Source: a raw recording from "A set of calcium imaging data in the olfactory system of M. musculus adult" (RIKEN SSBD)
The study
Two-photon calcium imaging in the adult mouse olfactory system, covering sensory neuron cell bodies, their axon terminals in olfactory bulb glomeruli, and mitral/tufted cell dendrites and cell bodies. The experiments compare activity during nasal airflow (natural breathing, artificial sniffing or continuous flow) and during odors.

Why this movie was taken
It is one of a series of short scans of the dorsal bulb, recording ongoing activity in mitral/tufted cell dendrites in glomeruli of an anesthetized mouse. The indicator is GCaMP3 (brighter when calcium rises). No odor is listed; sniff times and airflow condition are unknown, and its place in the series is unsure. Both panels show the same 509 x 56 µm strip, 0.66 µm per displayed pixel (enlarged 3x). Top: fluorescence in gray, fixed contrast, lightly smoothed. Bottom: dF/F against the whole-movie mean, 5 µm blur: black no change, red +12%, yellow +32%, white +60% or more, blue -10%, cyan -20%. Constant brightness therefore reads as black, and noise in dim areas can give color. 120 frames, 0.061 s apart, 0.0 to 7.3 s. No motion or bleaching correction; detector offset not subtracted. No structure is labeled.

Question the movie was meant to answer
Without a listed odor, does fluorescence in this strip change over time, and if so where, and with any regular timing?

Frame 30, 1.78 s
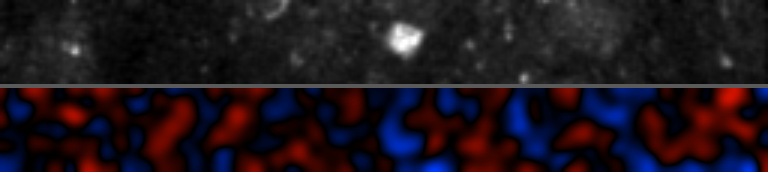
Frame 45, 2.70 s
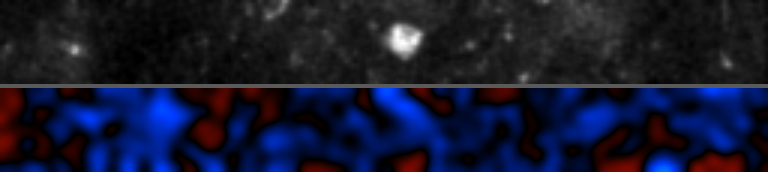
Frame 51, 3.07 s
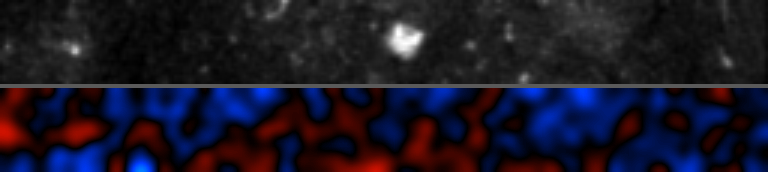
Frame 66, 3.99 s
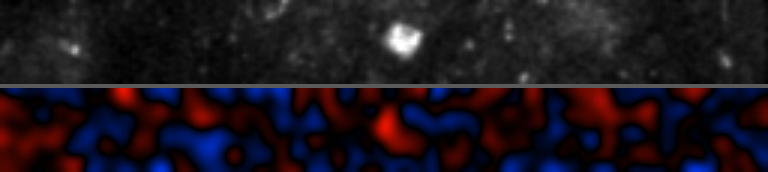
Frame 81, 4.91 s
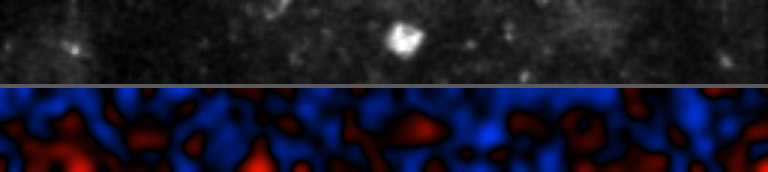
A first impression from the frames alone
Two-step local rise in a single tuft with no listed odor. Seen: the patch rises to about 7% at 3.31 s, returns near its mean, peaks at about 14% (nearly 30% at its brightest) at 3.62 s, and is still about 10% up at 3.74 s. Other tissue rises by only about 2% and the bright body does not brighten with it. The second decay, with a time constant near 0.3 s, suits GCaMP3. Inference: one glomerulus got spontaneous or airflow-driven input that its neighbours lacked. The fall between the peaks is too abrupt for the indicator alone, so noise or local depth movement contributes.

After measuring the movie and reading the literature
One smell-input patch brightens twice without listed odor
In an anesthetized mouse with no odor listed, one small patch of the brain's smell centre, probably part of one glomerulus, brightened twice within half a second while the tissue around it did not; the cause is untested, and similar local events appear in all three other recordings opened.

What cannot be tested comes first: there is no breathing trace, no calcium-insensitive channel, and no repeat scan of this patch. The cause therefore stays open.

What is seen is local. A hazy patch right of the bright body climbs to 5.5% at 3.31 s, falls to 0.3% at 3.43 s, jumps to 11.8% at 3.62 s and is still 7.4% up at 3.74 s. Averaged over three frames, the second step is matched by 0 of 78 same-size controls and the first by 1 of 78. The first is marginal on its own, but shares the second's footprint (r = 0.82). At 5 noise SD, 3 of 3 upward events and the 1 downward event in the strip fall in this patch. It is probably part of a glomerulus cut by the strip's top edge.

Is it two steps? A single plateau or climbing burst plus measured noise never gave so deep a dip (0 of 3042 draws), whereas decay of the first step does in 10%. So two rises are likely, and the fall need not be "too abrupt for the indicator". The fitted time constant is 0.19 s, not 0.3 s.

Could processing make it? The mean-based dF/F shifts the zero level and makes a bright event push other times down, and the blur spreads it, but neither creates a local rise; gray shows it too. Percentages depend on an unsubtracted offset. The strip was excerpted and the patch chosen after the fact. Shift and sharpness regressors leave the peak at 11.3%. A purely local depth change remains possible.

Other movies: 3 of 3 contain patch-confined rises (1, 5 and 8 events); 4 of 4 isolated examples survive motion regression, and 1 of 4 is two-humped.

Against a breathing explanation: without the event, the patch's 2-5 Hz power is ordinary (p = 0.34); peak phases scatter; strip jitter is at 3.8 Hz, or 0.26 s. The 2.9 Hz patch rhythm in movies 10 and 32 shares its frequency with image movement and shrinks by half or more after regression, so it is not clean support. Two successive breaths remain possible at about 25%; intrinsic or spontaneous sensory bursts, a deep breath or ambient odor are alternatives.

The nearest paper opened, PMC13116878, reports glomerulus-specific basal activity partly driven by airflow. PMC3578271 found no spontaneous neuropil transients apart from deep breaths, which counts against a spontaneous reading. The probable source, Iwata et al. 2017, could not be opened. What remains is one more example of known odor-free glomerular activity, with irregular two-step timing: real, but of modest interest.

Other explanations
1. Photon noise: second step excluded (0 of 9204); first step 1 of 9204 window-frames (overall 3%).
2. Movement: shift and sharpness regressors explain 7% of patch variance, less than time-shifted regressors do by chance (median 12%); local shift near the patch at most 0.12 px in frames 53-64. A local depth change that leaves sharpness elsewhere unaltered is not excluded (7%).
3. Deep breath: the only odor-free neuropil transients in PMC3578271 went with deep breaths. No multi-patch event or unusual shift at 3.6 s, but airflow not recorded (15%).
4. Successive ordinary breaths: interval plausible, but the rhythm tests above came out against (25%).
5. Intrinsic burst or spontaneous sensory firing independent of airflow: fits irregular timing and the dip; not separable (40%).
6. Ambient or residual odor: fits one responsive glomerulus; untestable (13%).
Items 3-6 are causes within the local-activity reading, with the remainder unassigned.
7. One burst with a noise notch: rejected for plateau or climbing burst (0 of 3042 draws); a less smooth single burst cannot be told from two inputs (20%).

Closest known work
Nearest opened: PMC13116878 (passages read): glomerulus-specific basal activity from spontaneous and airflow-evoked sensory firing and cholinergic input, reduced by anesthesia. Same: neighboring glomeruli differ without odor. Differs: steady ratio maps in awake mice, not sub-second events.
PMC7378796 (opened, passages): sniff-locked sensory terminals and M/T cell bodies in anesthetized mice; averages over breaths.
PMC6597857 (opened, passages): 22 of 231 superficial tufted cells excited by clean-air inhalation and 21 of 231 suppressed; 0 of 89 and 2 of 89 mitral cells; cell bodies, artificial inhalation.
PMC3578271 (opened, passages): no spontaneous neuropil transients except with deep breaths, dye-loaded mice. Contrary to a spontaneous reading, with a different indicator.
PMC3610170 (opened, passages): sniff-triggered summation in glomeruli.
Iwata 2017: not openable; closest by topic.
Left as new: only one more example, an irregular two-step event confined to one patch in a single 7.3 s scan.

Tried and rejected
Breathing clock in this patch: 2-5 Hz power p = 0.007 with the event but 0.34 without it; phases scatter.
The 2.9 Hz rhythm of movies 10 and 32 as a clean airflow signal: image shift in those movies has the same frequency, and motion regression cuts the patch rhythm from 5.18 to 1.39% and from 3.18 to 1.52%. R2 is near the time-shifted null, as two periodic signals would give, so breathing-driven activity and breathing movement cannot be separated.
My earlier reading that the dip may be noise in one burst: tested and mostly rejected.
Reader's "too abrupt for the indicator": the fall fits tau 0.19 s (p = 0.10), though tau was measured on the second decay of the same patch.
0.7 Hz spectral peak as a slow rhythm: about three events in 7.3 s.
Shared 2.7 Hz signal with x 100-200: cross-correlation about 0.25, significance untested.

